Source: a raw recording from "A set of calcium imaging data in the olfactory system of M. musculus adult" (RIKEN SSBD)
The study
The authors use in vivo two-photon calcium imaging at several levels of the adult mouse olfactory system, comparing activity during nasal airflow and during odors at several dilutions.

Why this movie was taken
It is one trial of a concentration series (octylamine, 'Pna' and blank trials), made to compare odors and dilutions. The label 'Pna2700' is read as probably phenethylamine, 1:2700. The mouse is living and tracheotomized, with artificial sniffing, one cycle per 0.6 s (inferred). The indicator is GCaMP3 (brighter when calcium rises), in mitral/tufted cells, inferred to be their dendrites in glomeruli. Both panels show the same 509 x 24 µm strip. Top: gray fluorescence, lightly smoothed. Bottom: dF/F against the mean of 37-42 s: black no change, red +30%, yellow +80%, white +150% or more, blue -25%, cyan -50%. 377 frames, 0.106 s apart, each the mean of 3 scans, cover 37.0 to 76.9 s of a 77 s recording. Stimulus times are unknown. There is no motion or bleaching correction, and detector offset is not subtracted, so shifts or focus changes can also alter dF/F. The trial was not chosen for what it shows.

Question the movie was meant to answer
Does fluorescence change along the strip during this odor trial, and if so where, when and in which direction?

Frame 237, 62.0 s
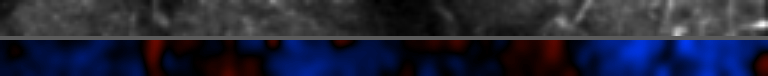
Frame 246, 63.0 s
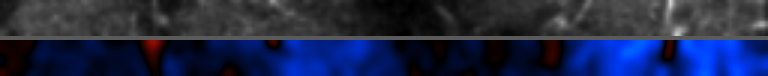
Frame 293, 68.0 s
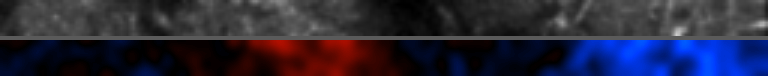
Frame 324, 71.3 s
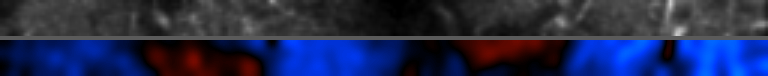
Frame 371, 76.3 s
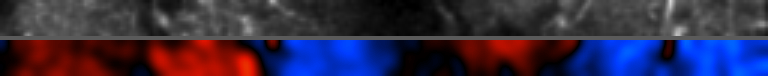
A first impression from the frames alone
A process inside the most odor-driven glomerulus is bright when airflow drive fails, dims, and brightens again when airflow stops. Frames: at the 56.0 s peak the patch is about 100% up, but a spot close to this process responds much less. While the patch sinks about 20%, the process stands out near its reference at 62-64.3 s, is faint at 66.6-70.0 s, and is distinct again from 71.2 s to the end, near or slightly above its reference. The patch stays about 20-25% low throughout, so contrast against a dimmer background cannot explain the dimming and return. Its two bright periods match the times when the gap-side tufts lack airflow swings. Note 17 recorded only the fall and slight upturn. Inference: it may belong to a cell of another glomerulus, or another cell class, that airflow-driven activity tonically inhibits. A small axial shift could also bring it in and out of focus.

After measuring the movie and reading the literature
A nerve branch brightens when its surroundings go quiet
In one living mouse's olfactory bulb, one thin branch inside a strongly odor-driven glomerulus brightened after the odor in all 3 trials with that odor, and again in 4 of 5 opened trials when the rhythmic airflow response stopped; the exception was a trial in which its surroundings stayed active.

Untested first: there is no z-stack, airflow record, drug or tracing, so focus, the ~70 s airflow stop, inhibition and cell type are inferred.

What is seen is a thin, steep process crossing the right-hand glomerulus, the patch most strongly driven by this odor. Relative to its flank it sits near 0.08 before the odor, rises to 0.37 at 62.6-64.2 s, falls to 0.13 by 66-68 s and returns to 0.39 after sniff-paced swings vanish near 70 s, while the flank stays flat. Landmarks hold position and nearly hold brightness. Averaging of scans and smoothing cannot create a local rise over a flat flank; one optical plane leaves axial movement possible.

Fitting the process's shape from another trial gives the same two episodes in 3 of 3 Pna trials. The blank has only the late episode (0.206), as expected without an odor, though its size depends on background subtraction (0.021 unsubtracted). Octylamine has neither. So the late brightening is 4 of 5 movies and the post-odor one 3 of 4 odor trials, all in one mouse. The process is not unique: another at x~152-156 rises in both episodes in 2 of 3 Pna trials.

The bright periods coincide with a quiet home glomerulus, whose own airflow rhythm fails after the odor and at 70 s, a correction to the reader, who named only the gap-side region. The likeliest reading is a spontaneously active neuron released from airflow-driven inhibition. Several measurements speak against a simple version. During octylamine the home rhythm fails at 56-60 s without the process appearing, and after 70 s the rhythm stops again without it, though the patch stays bright. A bump at 69 s in the main movie occurs during airflow. The anticorrelation with the home rhythm does not beat shifted controls at 5%, and is absent or weaker within 66-70 s. A separate rebound and airflow-off response, or a cell of a neighboring glomerulus, would also fit, and a different focal plane could explain octylamine.

Components are known. Odor-inhibited juxtaglomerular cells rebound after odor in 4 of 7 (PMC3578271); clean air suppresses some superficial tufted cells (PMC6597857). Population studies show no change or a fall when nerve input or airflow is blocked, so rising cells would be a minority. What remains new is one neurite within a driven glomerulus showing both brightenings. The record does not mention it; the likely source paper was not readable. Repeated airflow switching without odor, plus a z-stack, would decide.

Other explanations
1) Two separate mechanisms, a post-odor OFF/rebound response plus an airflow-off response (~25%): not excluded; the first peak comes 2.5-3.6 s after the odor response ends (~61.2 s). 2) Neurite of a cell of another glomerulus excited by airflow loss (~25%, overlaps with the best explanation): x175-250 and x470-540 rise after 70 s, but not at 62-65 s. 3) Focus shift (~5%): landmarks hold and timing recurs, but no z-stack; in Pna 1:900 the bright spot beside it falls slightly (-0.011, -0.015), and other patch pixels change by up to 0.07-0.13. 4) Unmasking against a dimming background (~3% in Pna trials: flank flat, result independent of coefficient). In the blank it matters: the stop-related rise is 0.021 unsubtracted, 0.105 at coefficient 0.5 and 0.190 at 1.0; the ridge is visible only afterwards, and the process then fluctuates (SD 0.065) over a flat flank (0.008), which favours a real signal. 5) Glial or vascular signal (~5%): thin fixed shape and repeatability weigh against, no marker. 6) Octylamine absence due to focal plane rather than biology: plane match 0.84 against 0.88 in Pna 1:900, which shows it; an injected +0.15 was recovered as 0.139, which tests the fit, not the focus. Not settled.

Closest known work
Nearest opened: PMC3578271: continuously active juxtaglomerular cells inhibited by odor (12% of responding cells), 4 of 7 rebounding above prestimulus firing, plus OFF cells (3%). Same: post-odor rise, inverse polarity. Differs: cell bodies, no airflow stop. PMC6597857 (opened): clean-air inhalation suppresses 21 of 231 superficial tufted and 2 of 89 mitral cells. Same: airflow suppresses some output neurons. Differs: phasic dips, no brightening on airflow stop. PMC3166066 (opened): nerve block left mitral/tufted spontaneous rates unchanged overall, a minority not excluded. PMC13116878 (opened): nostril plugging lowers mean glomerular activity, the opposite sign. PMC7378796 (opened): sniff-locking of output neurons, no such process seen in the passages read. Abstracts only: PMC5890244 (sister cells with mixed polarity), PMC6620393 (vasopressin tufted cells mainly inhibited by nerve input). Left as new: one neurite inside an odor-driven glomerulus showing both post-odor and airflow-stop brightening.

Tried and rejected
Background contrast: rejected for Pna trials (coefficients 0-1.1), only partly for the blank. Lateral shift: rejected. Focus: unlikely, not excluded. Sniff-locked antiphase swing while bright: no consistent peak above spectral noise, but in Pna 1:900 a 1.5-1.6 Hz peak appears (0.011 against median 0.007; 0.008 against 0.004), so weak locking is not excluded. Control by the gap-side patch alone: envelope correlations -0.79, -0.49, -0.53; the home patch fits better but also fails the shift control. Polarity during the odor: not measurable. Fixed unregistered ROI missed the process in other movies by 1-6 display px; replaced. Uniqueness: rejected, other thin spots rise in both episodes in some trials. Rendering: the movie is a 377-frame excerpt from 37 s, mean of 3 scans, lightly smoothed, one optical plane. Averaging and smoothing blunt the signal but cannot make a local rise over a flat flank; the 4-um blur hid its size. The single plane leaves axial motion open, and the excerpt hides any airflow onset before 37 s.

